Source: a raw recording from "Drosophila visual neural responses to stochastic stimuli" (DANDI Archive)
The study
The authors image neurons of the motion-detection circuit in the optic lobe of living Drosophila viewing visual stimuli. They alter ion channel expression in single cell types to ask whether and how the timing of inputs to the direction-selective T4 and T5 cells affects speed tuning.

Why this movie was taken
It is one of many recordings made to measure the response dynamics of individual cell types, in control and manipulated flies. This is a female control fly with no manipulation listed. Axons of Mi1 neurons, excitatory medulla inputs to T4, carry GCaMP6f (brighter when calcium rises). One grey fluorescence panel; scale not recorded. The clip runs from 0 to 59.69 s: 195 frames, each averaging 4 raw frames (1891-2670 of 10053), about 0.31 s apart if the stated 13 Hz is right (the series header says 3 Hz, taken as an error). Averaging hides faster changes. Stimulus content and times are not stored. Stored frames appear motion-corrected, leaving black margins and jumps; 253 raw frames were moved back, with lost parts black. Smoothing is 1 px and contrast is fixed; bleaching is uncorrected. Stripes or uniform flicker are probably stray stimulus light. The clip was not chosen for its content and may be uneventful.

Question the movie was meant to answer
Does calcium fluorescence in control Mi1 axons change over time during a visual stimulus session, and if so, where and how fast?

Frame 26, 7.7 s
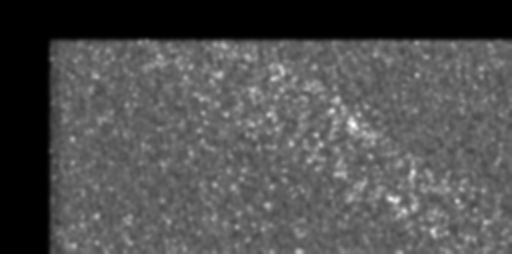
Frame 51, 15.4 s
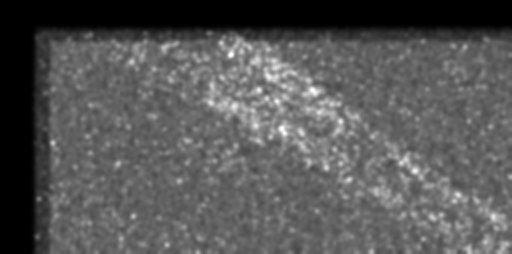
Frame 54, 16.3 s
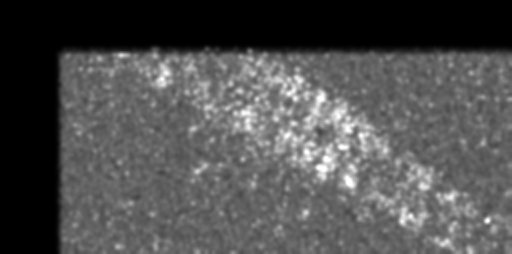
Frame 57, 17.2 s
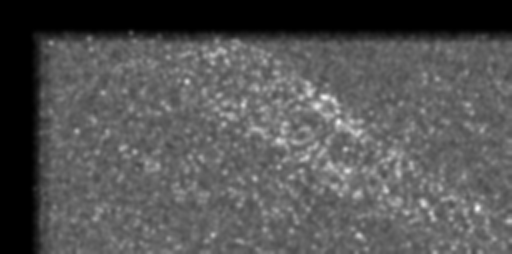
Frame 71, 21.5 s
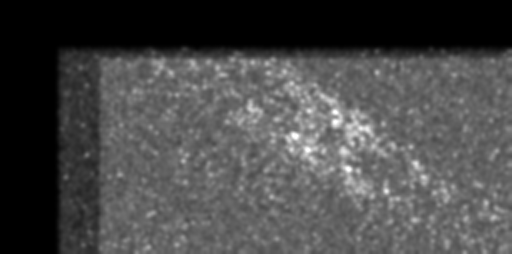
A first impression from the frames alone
The broadest Mi1 events may recur about every 10 s, which the notes' 'uneven intervals' miss. Seen in the notes and frames: the lower stretch brightens slightly at 6.2-6.5 s, and broad rises fall at 16.0-16.3, 26.2, 36.6-37.2 and 46.2 s. A strong but upper-weighted peak lies near 56.0 s. Post-event lows also sit roughly 10 s apart: near 7.7, 17.8, 28.3, 38.8, 48.0 and 58.5-59.1 s. Extra events (20.9, 27.7, 29.2, 49.5 s) hide the pattern. Inference: a repeated stimulus segment or trial structure may be driving the axons, so trial-averaged kinetics could be recovered without stimulus logs. Cautions: the pattern was picked after the fact, there are only six cycles, two of them are weak or partial, and the period in seconds depends on the assumed 13 Hz (about 130 raw frames).

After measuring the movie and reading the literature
Mi1 axons in one fly brighten every ten seconds
In two recordings of one fly, calcium in visual axons rises for about five seconds and falls for about five seconds, six times out of six in each, which most likely just reflects a stimulus shown in blocks, although no stimulus log was available to prove it.

What could not be tested comes first. No stimulus log is stored, and only 60 s of each recording was available, so the cause of the rhythm is inferred and the full-recording autocorrelation proposed by the first reader was not run.

Mi1 neurons signal brightening to the T4 motion detectors. The named broad rises in their axons are present, at 6.5, 16.3, 26.2, 36.9, 46.2 and about 56 s. They are a selection, since eleven peaks pass the same threshold. The stronger evidence comes from the whole trace: when the phase of a five-on, five-off template is fitted to the other blocks, the held-out block is brighter in its predicted half in 6 of 6 blocks (p 0.012). All three stretches give 6 of 6, though the middle one is borderline (p 0.056). Contrary to the finding, the folded rhythm explains most in the upper stretch (47%). It looks like a raised state of about five seconds rather than one repeated event, and fine waveforms are not shown to repeat.

Several measurements go against it. Folding the whole band is not significant over any period (p 0.11), the square cycle explains 28% of the variance, and the phase from the first half transfers poorly to the second. Image shift also follows the template in 5 of 6 blocks here, although it lacks the ten-second harmonics.

The same fly's second recording is much clearer. The held-out test gives 6 of 6 with 0.74 log units and no rotation matching it; the best period is 10.0 s and 0 of 1000 surrogates match. Image shift there gives 3 of 6. Corner background changes by under 1%. One block starts late, at 13.5 s. Among the other flies, two are weak or mixed and two are not significant, one clearly so (1 of 6). The claim is therefore limited to two recordings of one fly.

The best explanation, at about 80%, is ordinary: stimulus blocks of about five seconds separated by about five seconds of uniform or weak stimulus. The nearest paper opened, PMC10522332, describes five-second uniform interleaves as typical, in its behavioural section. The source paper could not be opened. Averaging four frames cannot by itself make such a cycle; flicker beating with the frame rate cannot be tested here but is unlikely given the flat off-halves. An intrinsic rhythm is not excluded.

What remains is practical: the block phase can be read from this fly's fluorescence, and five-second blocks agree with 13 Hz. Folding gives the block envelope, not fast response kinetics.

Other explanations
(1) Coincidence with after-the-fact event choice, about 5%: for, six cycles, folding any-period p 0.11 for the whole band and weak split-half; against, held-out 6/6 in both recordings of this fly and harmonic 0 of 1000 in the second. (2) An identical frozen 10 s segment, or a 30 s sequence of three blocks, about 8%: for, lag 30 s is highest in several movies (main 0.34, same fly 0.62, Slo 0.45); against, residual correlations at three cycles are about -0.14 and 0.09, though six cycles give little power. (3) Intrinsic or behavioural-state rhythm, about 4%: no log or behaviour recording, so untested; against, nearly square 5 s/5 s cycle at 10.0 s in the second recording. (4) Brain motion or registration, about 2%: for, left-margin shift follows the main template in 5/6 blocks; against, 3/6 in the second recording, which has the stronger cycle, and no 10 s harmonic statistic in the main movie. (5) Stimulus light leak, about 1%: for, lower corners follow the template (main 6/6, second recording 5/6); against, at 0.6-0.9% of background, while the band changes by tens of percent or more. These corners may also hold faint out-of-focus axon signal.

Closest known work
Nearest, opened: PMC10522332. Same: uniform mean-luminance interleaves typically 5 s long, 930 nm two-photon imaging at 6-13 Hz. Differs: the 5 s figure is in the behavioural stimulus section, and the imaged cells are T4/T5 and lobula plate neurons, not Mi1. Also opened: PMC6823504. Same: Mi1, about 13 Hz, stochastic binary flicker for about 10 min. Differs: voltage and glutamate indicators, dendrites, and no 10 s blocks in the passages read. Not openable: PMC9474608. Not opened, abstracts only: PMC8371135, PMC13211874. Left as new: only that the block phase can be read from this fly's fluorescence without the log; no new biology.

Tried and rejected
Shared sequence between movies by whole-trace cross-correlation: best values 0.46-0.50 only touch or slightly exceed per-pair 95% nulls, so not claimed. Background as a stimulus marker: mask-dependent and under 1%. Brain motion as cause: not supported, with a 5/6 margin coincidence in the main clip recorded. Repeating fine waveform: not shown. Processing: four-frame averaging (0.31 s) cannot by itself create a 5 s/5 s cycle, but beats between a fast flicker and the frame rate cannot be tested on averaged frames; the nearly flat off-halves of the second recording make that unlikely. The movie is one plane as far as recorded, so no projection is known to be involved. The 60 s excerpts limit every test to about six cycles. Partly covered averages were handled by a central window; two background dips near 10.5 s in the main movie remain.

